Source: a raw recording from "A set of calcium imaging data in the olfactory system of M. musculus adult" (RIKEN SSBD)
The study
Two-photon GCaMP imaging in living mice of sensory neurons, their axon terminals in olfactory bulb glomeruli, and mitral/tufted cells, comparing activity during nasal airflow and during odors at several dilutions.

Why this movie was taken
It is one trial of a concentration series that includes butyric acid, 'Hex' (hexanoic acid or hexanal) and no-odor blanks. Here the label indicates 'Hex' 1:900. The mouse is tracheotomized, with artificial sniffing at one cycle per 0.6 s (inferred). GCaMP3 reports calcium in mitral/tufted cells, inferred to be dendrites in glomeruli; no structure is labelled. Both panels show the same 509 x 24 µm strip (0.66 µm per pixel, enlarged 3x). Top: fluorescence, gray, lightly smoothed. Bottom: dF/F against the mean of 48-53 s, 4 µm blur: black no change, red +30%, yellow +80%, white +150% or more, blue -25%, cyan -50%. There are 207 frames, 0.106 s apart, each the mean of 3 scans, covering 48.0-69.8 s of a 73 s recording. Odor onset was not recorded; about 55 s is inferred from sampled trials of the series. Motion, bleaching and detector offset are uncorrected.

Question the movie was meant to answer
Does calcium signal along the strip change between the baseline and the odor period, and if so where, when, in which direction and for how long?

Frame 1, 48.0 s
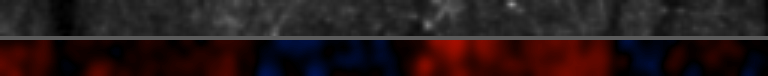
The strip probably crosses several glomeruli of the olfactory bulb, where mitral and tufted cells spread their apical dendritic tufts. In the mouse, sensory neurons expressing the same odorant receptor converge on a glomerulus and release glutamate onto these tufts, while periglomerular and short-axon cells restrain both partners. Depolarization and spikes that invade the tuft let calcium in, and GCaMP3 brightens, over tenths of a second. Airflow alone can drive the pathway, because many sensory neurons respond to air pressure [PMC8007577], so artificial sniffing gives the bulb a rhythmic input even without odor. The trial asks which glomerular territories a dilute 'Hex' odor excites or suppresses on top of that rhythm.

Now, about 7 s before the inferred odor onset, the dendrites are in their airflow-driven or spontaneous state, and it is not uniform. Calcium signal is only about 10% above the baseline mean along roughly 120-130 µm just past mid-strip, wide enough for one or two glomeruli, and ends sharply near a dark gap, perhaps a vessel. The neighboring stretches sit near or slightly below the mean. This patchiness fits separate glomerular units at different points of their ongoing activity, though tissue motion could contribute, and one frame cannot show whether it follows the sniff.

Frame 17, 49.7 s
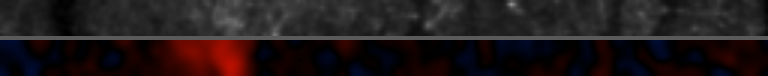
Well before the inferred odor onset, the mitral/tufted dendrites are rising and falling in calcium about once every 0.6 s, as expected if each artificial sniff excites them through mechanosensitive sensory neurons. Signal peaks near 48.0, 48.5 and 49.2 s, by only about 5-11% where the beat is clearest, and falls back in between. The tissue moves sideways by less than about 0.1 µm, and the stretch before the mid-strip gap joins weakly, so motion or a uniform focus change is an unlikely source; local focus shifts could still add.

The territories do not contribute equally each time. The region just past mid-strip that led at 48.0 s peaks again at 48.5 s, weakens at 49.2 s and is near its mean now. Instead, a patch about 50-60 µm wide, in the first third of the strip, has risen within about 0.2 s to some 15% above baseline, 20-25% at its strongest. Its size and sharp edge fit one glomerulus, whose tufts probably depolarize together through shared sensory input and dendritic coupling.

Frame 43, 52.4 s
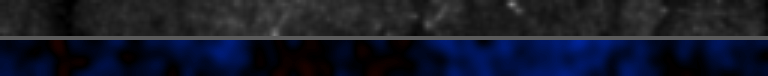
The mitral/tufted dendrites are still in their pre-odor state, beating gently with the artificial sniff. The single-glomerulus burst seen at 49.7 s was brief: its patch is slightly below the mean by 50.1 s. A fall within about 0.4 s fits a short volley of depolarization, followed by calcium extrusion and GCaMP3 unbinding. The patch then rises only 1-5% at 50.3, 51.0, 51.5 and 52.1 s, so successive sniffs do not recruit this glomerulus equally.

Beyond the mid-strip gap, dendrites keep the same 0.6 s rhythm, with peaks about 3-5% above the mean at 50.3, 51.0, 51.5 and 52.1 s and lows about 5-8% below it at 50.1, 50.6, 51.3 and 51.9 s. Such regular, shared cycling fits airflow input reaching several glomeruli; the stretch just before the gap hardly beats, which speaks against a uniform focus shift. A narrow territory, about 30 µm wide, stands slightly above its neighbors at 50.1 s, so local drive persists too.

The present dip, about 7% below the mean, is one more trough and need not mean inhibition: the reference mean includes the active peaks, so pauses between them fall below zero.

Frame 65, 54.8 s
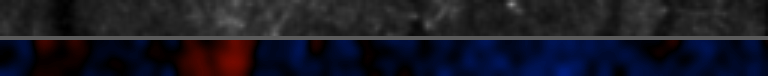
The mitral/tufted dendrites end this interval with one territory active alone, around 50 µm wide and in the first third of the strip. It stands roughly 10% above the mean, while much of the strip beyond the mid-strip gap sits about 5% below, in a trough of the sniff rhythm. It overlaps the patch that burst at 49.7 s, so the same glomerulus is probably being recruited again.

The same territory already burst at 53.8-54.0 s, to about 14%, as strongly as at 49.7 s, and rose by 7% at 54.6 s. The 130 µm region that led at 48.0 s reached about 10% at 53.3 and 53.9 s. The stretch just before the mid-strip gap and the last fifth hardly joined, which fits sniffs recruiting glomeruli unequally better than a uniform brightness change, though local focus shifts remain possible. Most of that rise was gone by 54.3 s.

The renewed activity falls close to the inferred odor onset. Having fired similarly before, the territory cannot yet be said to respond to odor; the next sniffs must show whether it strengthens or persists.

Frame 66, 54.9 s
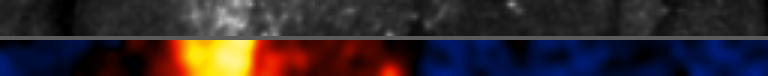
The mitral/tufted dendrites of one territory have now fired much harder than at any earlier moment. In one 0.1 s step, the roughly 50 µm patch in the first third of the strip climbs from about 10% to about 90% above the mean (60-115% across it), some six times its 15% burst at 49.7 s. So steep a rise, given GCaMP3's slow kinetics, suggests many tufts depolarizing together, probably through a synchronized glutamate volley from the sensory axons plus dendritic coupling. The patch at 54.8 s now looks like the start of this rise.

Fine dendritic structures brighten in place, which argues against sideways motion. The dendrites between the patch and the mid-strip gap rise more modestly, about 5-30%, most of all close to the patch, perhaps from weaker input or out-of-focus light. Beyond the gap, signal stays about 5% below the mean, so the drive is selective.

Strength and timing favor an odor response, but onset is only inferred, and one strong sniff remains possible.

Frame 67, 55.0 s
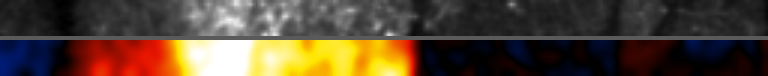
The mitral/tufted dendrites are now responding across at least two more territories, about 0.1 s behind the first. The roughly 50 µm patch climbs further, to about 150% above the mean. The next 100 µm or so, up to the mid-strip gap, jumps from about 5-30% to 60-125%. On the patch's other side, about 65 µm of dendrites rise in the same step from near their mean to about 25-30%.

The middle stretch brightens in its own fine processes and stays strong right up to the gap, so the out-of-focus light suggested at 54.9 s cannot be its main source. It probably holds one or two separate glomeruli whose sensory neurons are driven more weakly or cross threshold later; excitation spreading between glomeruli is less likely but not excluded.

Beyond the gap, dendrites only return to about their mean, including the region that led at 48.0 s, and the stretch before the first dark gap stays slightly below. Drive this strong and unlike the earlier airflow pattern favors odor input, though its duration is still unknown.

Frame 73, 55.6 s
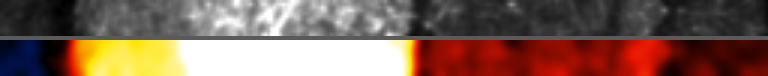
The mitral/tufted dendrites are holding the response and building on it with the next wave of input. All territories between the first-tenth and mid-strip gaps rise by 55.1-55.2 s; most sag to 55.4 s, then rise again by 55.6 s. That spacing is close to the sniff cycle, so each inhalation probably delivers a fresh sensory volley before calcium clears and GCaMP3 unbinds, and the signals add.

The territories differ in retention. The first responder hardly sags, holding near 180-190%, and now reaches about 200%. The middle stretch slips from about 165% to 145% and then climbs to about 210%. The 65 µm flank drops from about 54% to 37%, then reaches about 95%. Weaker or briefer input could explain its deeper dip.

Beyond the gap, dendrites rise to about 16%, fall almost to the mean, then reach about 18%, led by a 30 µm territory at 26%. These peaks exceed the 10-11% seen on any earlier sniff there, so weak odor drive, or a change of flow with odor delivery, is probably adding to the airflow rhythm. Persistence across two waves makes a single strong sniff less likely.

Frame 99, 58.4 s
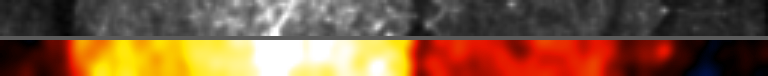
The mitral/tufted dendrites sustain the strong response for over 3 s, re-excited by every sniff, which makes one strong sniff an unlikely cause. All responding territories swell and sag together every 0.6 s, with the first responder peaking about 0.1 s ahead of its neighbors. Calcium never clears between volleys, so the swings ride on a high floor.

The territories age differently. The first responder's peaks shrink from about 200% at 55.6 s to 164% at 58.0 s and its troughs deepen from about 145% to 105%, while the flank keeps peaking at 119-125% and the middle stretch loses little. Its present low is partly a trough, but the shrinking peaks show real decline, perhaps receptor adaptation, transmitter depletion or periglomerular inhibition; bleaching would not spare the neighbors.

Beyond the mid-strip gap, weak drive builds with successive sniffs, from a 33% peak at 55.8 s to about 50% at 57.6 s, with lows of 14-25%. That is far above the 11% pre-odor peaks, so weak, late odor drive probably contributes. The 30 µm territory peaks earlier, near 47% at 57.0 s, then weakens. The last fifth rises only about 10% per sniff, so a uniform focus shift fits poorly.

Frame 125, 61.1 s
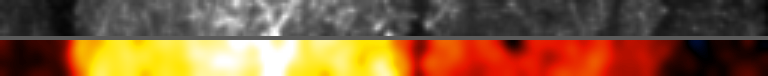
The mitral/tufted dendrites stay in the odor-responsive state for a sixth second, still driven once per 0.6 s sniff, but the drive begins to fail in some territories. The first responder keeps swinging by about 50-65%, while its peaks decline from about 157% at 58.6 s to 127-134% and its troughs from about 97% to 67%. So the sag at 58.4 s was a trough on top of a slow decline, compatible with receptor adaptation, transmitter depletion or inhibition. The flank holds better, peaking at 112-126%, with lows near 70%.

The change comes with the last sniff. At 61.0-61.1 s the first responder rises as strongly as before, but the flank reaches only 86%, and the middle stretch, which regularly climbed by about 50%, gains only some 10-20% and sits near 90-145%. Separate glomeruli are therefore losing their input at different times, the middle stretch first, which a shared focus shift would not do. Odor leaving the nose, receptor adaptation or local inhibition could explain it.

Beyond the gap, weak drive persists without loss, peaking at 33-39% on each sniff with lows near 13-16%, while the last fifth rises about 10% or less.

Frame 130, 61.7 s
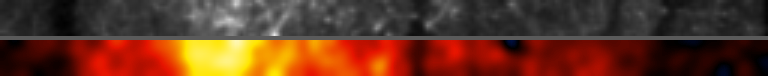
The mitral/tufted dendrites are losing calcium almost everywhere, and one glomerular territory is already being driven again. From 61.1 to 61.4 s all the responding territories fall together. The first responder then reverses, from about 60-80% at 61.4 s to about 100% now, while its flank keeps sinking, from roughly 80-100% to 25-30%, its lowest level sampled since the early response. Much of the middle stretch drops to 35-60%. This split favors a fresh sensory volley onto one glomerulus over a focus shift.

The flank loses about half its signal in some 0.3 s, a speed compatible with calcium extrusion and GCaMP3 unbinding once drive weakens, so active inhibition is not required. Beyond the gap, dendrites fall from 30-40% to about 15%, then begin a slight recovery near the gap.

The first responder also led at 54.9 s, so its sensory neurons are probably the most sensitive. The others may join a few tenths of a second later; if they do not, odor is probably fading or adaptation is growing.

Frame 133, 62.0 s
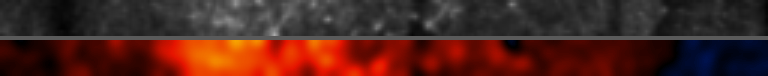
The mitral/tufted dendrites of the other territories have not followed the first responder's renewed burst; the odor response is collapsing in the flank and middle stretch. The first responder peaks at about 95% above the mean at 61.7 s and falls steadily to roughly 45% by 62.0 s, so its volley was brief and this low may only be the pause before the next sniff. Its flank keeps declining, from about 25% to 10%, with no new rise, and the middle stretch slips from about 46% to 28%.

The recruitment that trailed the first responder by about 0.1 s at 55.0 s is missing, which suggests weaker sensory drive: odor leaving the nose, receptor adaptation or growing inhibition. The smooth decay itself, with the flank falling to a third in about 0.4 s, needs only calcium clearance and GCaMP3 unbinding.

Beyond the gap, dendrites rise slightly to about 22% at 61.8 s, then sink to about 12%, one weakened sniff. The last fifth dips about 4% below its mean, no further than in its earlier troughs, so this is probably the airflow rhythm rather than inhibition.

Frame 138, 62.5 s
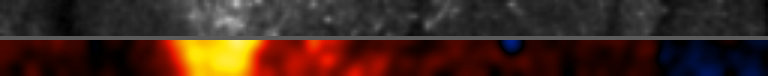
The mitral/tufted dendrites of the first responder fire hard again, now essentially alone. Their signal climbs from about 45% above the mean at 62.0 s to nearly 120% by 62.3 s, with most of the rise in one 0.1 s step, then eases to about 80%. This burst follows the last by about 0.6 s, so the next sniff probably delivered another sensory volley, and it is larger than the one at 61.7 s.

The flank sinks to about 3% and the middle stretch to about 18%, without a new rise. Such sharp borders around a strong burst show that little light or excitation spreads sideways, supporting separate drive to the neighbors earlier. Perhaps falling odor now reaches threshold only for the most sensitive sensory neurons, though adaptation or inhibition could also silence the others.

Beyond the gap, dendrites dip close to their mean, return to about 10% at 62.4 s and slip again, resembling airflow drive. The small below-mean spot there probably reflects a bright process shifting at the strip edge, not inhibition.

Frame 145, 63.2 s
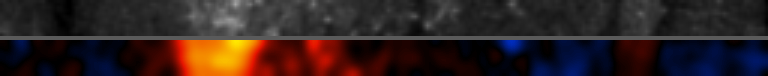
The mitral/tufted dendrites of the first responder now fire in a rhythm largely their own. Their signal eases to about 60% above the mean at 62.6 s, climbs to about 110% by 62.8 s, then falls to roughly 55-60% by 63.2 s. This burst follows the one at 62.3 s by about 0.6 s and is nearly as large, so sensory volleys probably still arrive with each sniff, without strong adaptation from one to the next.

The flank has sunk to about its mean, and the middle stretch averages only about 11%, held mostly in scattered processes, with no matching burst. Their odor drive has probably dropped below threshold, or inhibition holds them down.

Beyond the mid-strip gap, dendrites dip slightly below the mean, rise by about 10% at 62.9 s and sink again, much like the pre-odor pattern. A territory about 25-30 µm wide beside the last fifth reaches about 15% and briefly stays above its neighbors, suggesting weak local drive on top of airflow or focus changes.

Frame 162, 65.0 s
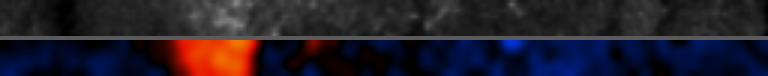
The mitral/tufted dendrites of the first responder keep bursting alone, while their floor of calcium drains away. Their signal peaks at about 107%, 96% and 87% above the mean at 63.5, 64.1 and 64.6 s, repeating every 0.6 s, and sinks lower between bursts, from about 57% to 40% by 65.0 s. Each burst still adds about 45%, so sensory volleys probably arrive with each sniff at similar strength, while the calcium built up during the main response clears or drive between sniffs weakens. Bursts this large still exceed those seen before odor, so lingering odor or an after-discharge is plausible.

The flank and much of the middle stretch are back near or slightly below their mean, leaving a small group of processes slightly raised. This slow decline, without a matching beat, fits ended drive.

Beyond the mid-strip gap, dendrites rise by only 4-9% with each burst and fall 3-7% below the mean in between, much as before odor. Even the last fifth joins by about 5%, so airflow drive, a focus shift or both may contribute; the middle stretch's lack of a beat argues against a uniform shift.

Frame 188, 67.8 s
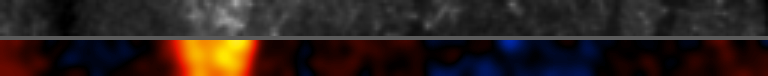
The mitral/tufted dendrites of the first responder remain in a private, elevated state some 6 s after the neighboring territories lost most of their signal. They burst with every 0.6 s sniff, and both peaks and lows recover for a while: the peaks grow from about 83% above the mean at 65.3 s to about 100% at 65.9-66.4 s, then ease to 80% at 67.7 s, and the lows go from 40% to 50% and back to 43%.

The draining of the floor described at 65.0 s has therefore leveled off for now. Before odor this patch returned to its mean between bursts; now it does not, suggesting lingering odor on sensitive sensory neurons or a self-sustaining after-discharge through dendritic coupling. The temporary recovery could reflect fluctuating sensory input or changing inhibition.

The flank and middle stretch stay within about 5% of their mean, with no comparable beat. Beyond the gap, dendrites swing by about 8% and peak 0.1-0.2 s after the first responder at 66.4-66.6 s, which fits separate drive better than a shared focus shift. That region sits about 4% below its baseline on average, but a no-odor trial of the series drifts down equally there, so odor-driven inhibition is not needed.

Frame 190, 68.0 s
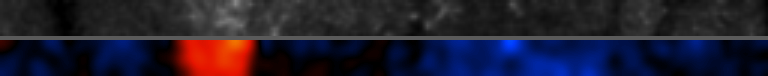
The mitral/tufted dendrites of the first responder are between bursts, losing calcium quickly. Their signal falls from about 60-80% above the mean to 50-60%, then 30-45%, in 0.2 s. That speed fits calcium extrusion and GCaMP3 unbinding after a sensory volley ends, so active inhibition is not required. This is close to the low at 65.0 s, perhaps slightly below it, so the leveling suggested at 67.8 s is still uncertain, but the territory remains the only one clearly elevated.

The other dendrites sink with it by a smaller amount, from near their mean to about 5-10% below, and to 10-15% below in the 130 µm region beyond the mid-strip gap. Bleaching is too slow to explain a drop within 0.2 s, though it could add to the standing deficit. A shared pause in airflow drive is likely, with a focus shift possible; the deeper spot again lies on a bright process at the strip edge, where slight motion matters most.

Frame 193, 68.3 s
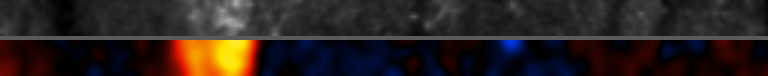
The mitral/tufted dendrites of the first responder are being driven again, so the low at 68.0 s was a trough between bursts. Their calcium climbs from about 30-45% above the mean to 45-60% by 68.1 s and 65-90% by 68.2 s, then holds. A rise within 0.2 s fits a fresh sensory volley, probably the next sniff. The side toward the middle stretch brightens most, perhaps because tufts there are denser or more active. If this plateau is the peak, the burst is smaller than those of 62-64 s, hinting at slowly fading drive.

The middle stretch stays slightly below its mean, so the burst remains private. Beyond the mid-strip gap, the 130 µm region lags, still about 10% low at 68.1 s, then returns close to its mean by 68.3 s, while the last fifth edges above. This fits returning airflow drive, with a focus shift possible, and makes bleaching a minor part of the earlier deficit. Only the spot on the bright process stays low.

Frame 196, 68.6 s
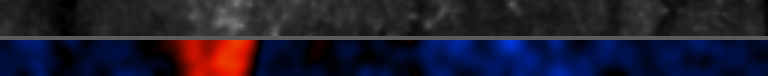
The mitral/tufted dendrites of the first responder have finished another burst, and calcium is leaving them again. Their signal peaks at about 65-90% above the mean at 68.2-68.3 s, then declines steadily to roughly 25-40% by 68.6 s. This low follows the one at 68.0 s by about 0.6 s, so a complete burst fits one artificial sniff. The fall needs only calcium extrusion and GCaMP3 unbinding after the sensory volley.

The peak stayed below those of 62-64 s and the low is slightly deeper than at 68.0 s. That supports slowly fading drive over the leveling suggested at 67.8 s, though one cycle is thin evidence.

Beyond the mid-strip gap, dendrites slip from near their mean to 5-15% below, including the last fifth, repeating the dip at 68.0 s. The middle stretch barely changes, so a shared pause in airflow drive fits better than a uniform focus shift, though local shifts remain possible.

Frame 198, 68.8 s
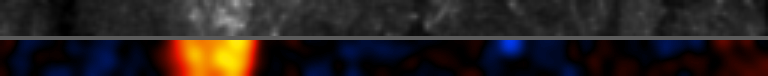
The mitral/tufted dendrites of the first responder fire their next burst on schedule. Calcium climbs from about 28% above the mean to 50% at 68.7 s and about 64% at 68.8 s, with the larger step first, as expected when a brief sensory volley opens calcium entry and GCaMP3 follows. The previous rise began about 0.6 s earlier, matching the artificial sniff as in the cycles before. Tufts across the whole territory brighten together, most strongly again on the side toward the middle stretch.

This burst adds about 36%, the same as the one at 68.2 s, but starts from a lower floor and peaks slightly lower. The peaks have slipped from about 100% at 65.9-66.4 s through 89%, 80% and 68% to the present 64%, so the fading favored at 68.6 s continues, slowly. Part of it is a draining floor, part a weaker volley: earlier bursts in this run added about 45-55%.

The flank and middle stretch remain near their mean. Beyond the mid-strip gap, dendrites recover to about their mean, and the last fifth edges just above it, probably from returning airflow drive, with a focus shift possible.

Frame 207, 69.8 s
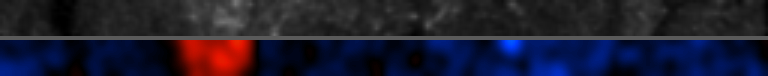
The mitral/tufted dendrites of the first responder still burst with every sniff about 15 s after their response began, but ever more weakly. Their calcium falls to about 24% above the mean at 69.2 s, returns to 63% by 69.5 s and sinks to about 22% now. Lows at 68.0, 68.7, 69.2 and 69.8 s match the 0.6 s artificial sniff and deepen from 32% to 22%. The last three peaks lie close together, at 68%, 64% and 64%, yet against 100% at 65.9-66.4 s the activity has clearly faded, which fits odor slowly clearing from the nose, adaptation, or an after-discharge running down. The floor stays above the pre-odor mean, probably because lingering odor keeps these sensitive sensory neurons driven, or intrinsic dendritic excitation outlasts it; the trial ends before recovery.

Elsewhere, dendrites sit near their mean at each peak and slip by up to about 10% below it in each trough, most clearly beyond the mid-strip gap. Shared airflow drive fits, though sniff-locked local focus shifts could add. The odor's lasting effect is therefore confined to one glomerular territory; the others responded only transiently.

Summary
Sensory axons drive mitral/tufted dendritic tufts in glomeruli, and GCaMP3 reports the resulting calcium. Before odor, the dendrites fluctuated by about 5-10% every 0.6 s, as expected from airflow, with 15% bursts in one 50 µm territory at 49.7 and 53.9 s. From 54.8 s that territory rose to about 150% above its mean by 55.0 s. The middle stretch and, more weakly, the 65 µm flank followed about 0.1 s later. Dendrites beyond the mid-strip gap built up over several sniffs, peaking near 50% at 57.6 s.

The response lasted about 6 s and beat with every sniff, as volleys added before calcium cleared. The first responder's peaks shrank by about a third, from 200% to about 130%, while the flank held at 112-126%. The last sniff, near 61.0 s, already failed to recruit the middle stretch. The flank then decayed to its mean by about 63 s and most of the middle stretch by 65.0 s. The first responder kept bursting alone with each sniff, its peaks fading from about 118% at 62.3 s to 64% and its lows to 22%, with a brief recovery at 65.9-66.4 s.

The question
Yes: calcium rises, strongly and selectively. The first responder reaches about 200%, the middle stretch about 190-240% and the flank about 125%, from 54.8-55.0 s to about 61 s. Dendrites beyond the gap rise weakly, the last fifth by about 10%, and the tissue before the first-tenth gap not at all. One territory stays elevated to 69.8 s. Frames 54.9-55.6, 58.4, 61.7 and 67.8-69.8 s show this best.

A no-odor trial of the series lacks the strong response: the first responder peaks at 18%, the flank at 7% and the 130 µm region at 16%. It does show sniff-locked rises of about 30% in the last fifth and the 30 µm territory from 55 to 61 s, so odor delivery itself, or contamination, adds weak drive; the 30 µm response here is only partly odor. A trial labeled 1:8100 repeats the main pattern almost exactly. Onset is inferred, recovery is incomplete, and the label's dilution need not equal concentration at the nose. No odor suppression appears: the late dips of up to about 10% beyond the gap occur equally in the no-odor trial, whereas butyric acid trials show what a sustained deficit looks like.

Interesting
1. The first territory to respond was the last to remain active. Its sensory neurons may have the lowest odor threshold; I am only moderately sure, because the 1:8100 trial still recruited every territory at nearly the same strength. Much greater dilutions, with concentration measured at the nose, would test whether it alone responds.

2. Its late bursts repeat every 0.6 s while its neighbors are nearly silent. Lingering odor gated by each sniff could do this, as incomplete odor clearance has been proposed for brief after-responses in a similar preparation [PMC6597857], or a dendritic after-discharge paced by airflow. The 1:8100 trial shows a similar fading series, which speaks mildly against simple washout unless the true concentrations were alike. Pausing airflow after odor, imaging the sensory terminals, and local glutamate-receptor block would separate these.

3. The same territory burst before the inferred odor. The no-odor trial shows bursts of the same size (14-18%) there, so this is probably ordinary airflow-driven or spontaneous activity of a lively glomerulus rather than odor left from an earlier trial. Blanks at graded airflow, with the sniff pump and odor valve recorded, would settle it.

